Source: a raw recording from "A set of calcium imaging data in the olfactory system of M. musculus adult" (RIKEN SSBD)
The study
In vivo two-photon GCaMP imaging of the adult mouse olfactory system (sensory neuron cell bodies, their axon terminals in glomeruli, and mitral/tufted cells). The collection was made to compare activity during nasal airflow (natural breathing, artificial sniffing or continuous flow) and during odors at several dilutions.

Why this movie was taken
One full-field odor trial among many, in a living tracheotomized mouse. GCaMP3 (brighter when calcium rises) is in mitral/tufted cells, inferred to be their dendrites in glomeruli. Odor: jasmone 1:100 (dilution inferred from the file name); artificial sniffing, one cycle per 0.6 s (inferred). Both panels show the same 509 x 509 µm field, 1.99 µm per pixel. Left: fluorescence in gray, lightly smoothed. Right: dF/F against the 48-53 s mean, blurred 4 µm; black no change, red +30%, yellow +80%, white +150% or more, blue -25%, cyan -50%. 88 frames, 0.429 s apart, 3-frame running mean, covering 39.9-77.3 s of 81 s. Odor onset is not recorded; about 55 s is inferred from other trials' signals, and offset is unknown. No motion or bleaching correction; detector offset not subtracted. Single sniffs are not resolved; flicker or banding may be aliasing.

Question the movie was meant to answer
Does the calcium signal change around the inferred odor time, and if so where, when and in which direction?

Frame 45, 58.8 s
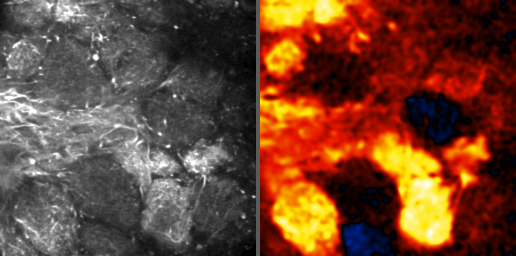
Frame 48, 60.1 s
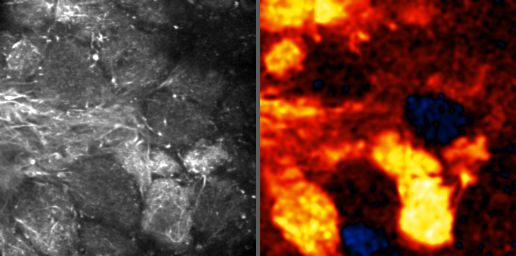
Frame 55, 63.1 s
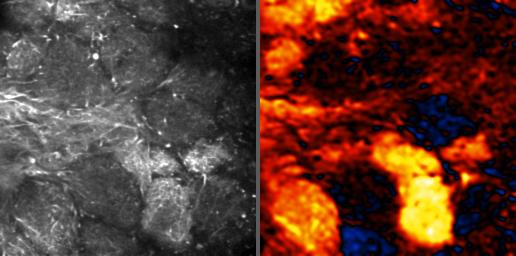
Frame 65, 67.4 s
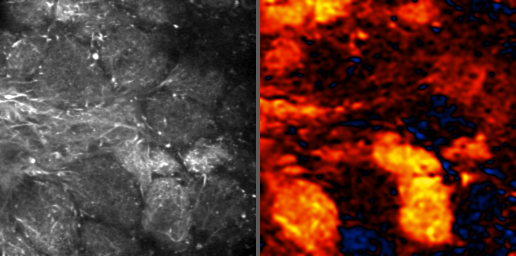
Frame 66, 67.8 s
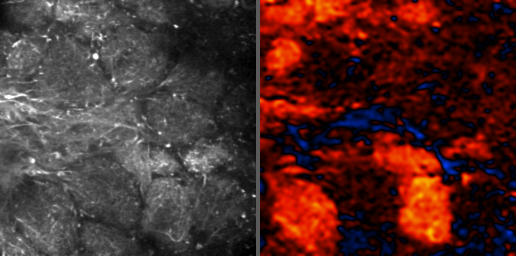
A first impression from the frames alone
A late glomerulus: delayed climb, slight brightening as others collapse, slow decay, late undershoot. Seen: it stands out only from about 57.1 s, reaches about 65% over two seconds, declines to about 31%, rises to about 38% at 67.8-68.7 s while most responders collapse, decays over several seconds, and slips about 7% below reference by 76.4 s. Nearby responding glomeruli rose within the first frames, so row timing and averaging cannot give the 1.1-1.3 s delay. The summary records it in three trials. Inference: slow odor build-up and clearance in part of the epithelium, late recruitment of a lower-affinity receptor, release from inhibition, or an onset-delayed plus offset response. The offset brightening is not what simple slow clearance predicts.

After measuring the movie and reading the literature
One smell unit starts late and rebounds
In all three recordings of the same odor in one mouse, one small input unit of the smell centre lit up about a second later than most of its neighbours, brightened briefly again when the odor apparently ended and the others went dark, and then took several seconds to fade; why is not known.

Most responding glomeruli in this field of mitral/tufted dendrites light up together and go dark together, but one small glomerulus does not. In 3 of 3 jasmone trials from one mouse it climbs late, sags during the odor, brightens again as its neighbours collapse, and fades over several seconds.

The lag is seen. Half-rise comes at 56.8-57.1 s, against 55.6-56.1 s for fast glomeruli, and peak at 58.8 s in every trial, against 56.7-57.5 s. A weak signal starts earlier, so this is a slow climb as well as a delay. All glomeruli share the same running mean, so averaging cannot create the difference.

The second brightening is also seen. From 0.40-0.44 the signal returns to 0.51-0.64 at 68.3-68.7 s, when fast glomeruli are past half-collapse. It beats every comparison window in all three trials, narrowly in trial 8, in each half of the glomerulus, and more strongly after the surrounding ring is subtracted. In-plane motion is absent at offset in the trial with the largest bump. Axial movement cannot be fully excluded. The later undershoot is shared by other glomeruli and is not a feature of this one.

The rebound is rare. It is the only one of 11 odor-excited regions to pass in all trials; another slow glomerulus passes in none. Two odor-suppressed glomeruli rebound at the same moment, in 3/3 and 2/3 trials.

The cause is untested. Slow arrival and clearance of odor explains lag and tail but gives no second rise. I lean, at about 40%, to slow excitation masked by inhibition from stronger glomeruli and released when they stop, chiefly because suppressed glomeruli rebound together with it. The evidence against is real. On held-out trials a separate brief offset drive predicts better in 3/3, one nearly tied, and inhibition improves little on slow kinetics. Ripples run in phase with the neighbours, not opposed. So a separate offset response is a close rival, at about 30%, and recovery from saturation remains possible.

The parts are published: slow mitral responses and occasional offset responses, offset and rebound cells around glomeruli, and, nearest, glomerular offset responses tentatively attributed to release from inhibition. What is left is a late excited glomerulus that shows both, not found in the passages read. The source paper could not be retrieved and may plot it.

Varying odor duration, imaging its receptor axons and blocking GABA locally would separate the explanations. With one animal, field, odor and dilution, no stimulus trace and no blank, no wider claim is made.

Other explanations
1. Separate offset drive (receptor neurons released from odor inhibition, intrinsic rebound, cortical feedback) added to a late onset response: best held-out fit in 3/3 trials, though its timing was chosen to match an offset. About 30%.
2. Receptor neurons or dendrites saturated or in depolarization block, recovering as odor falls: the form tried fitted poorly (rms 0.046, bump 0.01), but only one form was tried. About 15%.
3. Slow build-up and clearance alone: no bump, rejected as whole account; may supply the slow drive. About 5%.
4. Flow or pressure change at valve closure: no trace to test; ring and large quiet neighbour lack the bump in 3/3. About 5%.
5. Artefact. Row timing and the 3-frame mean can smear by about a frame but apply equally to all glomeruli and cannot make a rise during a common fall. In-plane shift around offset is 0.15 px in trial 7 and none in trials 8 and 9; trial 9 has the largest bump, and unregistered data give the same. Ring subtraction strengthens it. Axial movement cannot be excluded outright; sniff aliasing is covered only by the null windows. Under 5%.

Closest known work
Nearest: PMC13066794 (opened at keyword passages). Mouse mitral/tufted glomeruli show OFF responses anticorrelated with ON responses; release of odor-evoked inhibition is suggested. Same: glomerular mitral/tufted calcium after odor end. Differs: population vectors, with nearly exclusive ON and OFF ensembles. Left as new: one late, odor-excited glomerulus that also re-brightens at offset.
PMC4219419 (opened at passages): mitral cells with slow rise and decay, late peaks, occasional OFF responses; none in almost 1000 tufted cell-odor pairs. Differs: cell bodies, not both in one glomerulus.
PMC3578271 (opened at passages): juxtaglomerular OFF cells whose response follows odor duration, and inhibited cells with rebound. Differs: other cell class.
PMC6768483 (opened at passages): receptor-input response times vary by region and odor. Differs: no such rebound in the passages read.
PMC8127944 (opened at passages): mitral/tufted glomeruli in plumes; notes rebound after inhibition in tufted cells.
PMC7073388 (opened at passages): latency and decay similar in homologous TAAR glomeruli.
PMC11908152 (keyword search found no match; abstract): divisive normalization, non-monotonic outputs; concentration, not offset.
PMC6397951 (abstract only): glomerulus-specific onset latencies in juxtaglomerular cells.

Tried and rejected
- Slow-only kinetics: no bump.
- Inhibition as the best-fitting account: supported on the three-trial mean (rms 0.031), not upheld on held-out trials against a separate offset drive.
- Subtractive against divisive inhibition: not resolved (0.048 v 0.047 jointly; 0.031 v 0.040 on the mean).
- Non-monotonic odor response: no useful bump in the form tried.
- Rebound as a general property of slow glomeruli: the second slow one (x 155, y 12) is late in half-rise (57.5-59.0 s) and decay (69.4-69.9 s), but its bump is -0.087 / -0.016 / 0.051, 0/3 above null.
- Rebound everywhere: of 15 regions, 2 pass in 3/3 trials (this one and one suppressed), 1 in 2/3 (suppressed), 2 in 1/3, and 10 in none.
- Spill-over from neuropil: ring subtraction strengthens the bump.
- Distinctive late undershoot: not specific.
- Antiphase ripple: looked for, opposite sign found.
- In trial 7 the pattern inside this glomerulus matched baseline less well by 71-73 s (0.75 against 0.89 before offset), unexplained; during the bump it was 0.87.

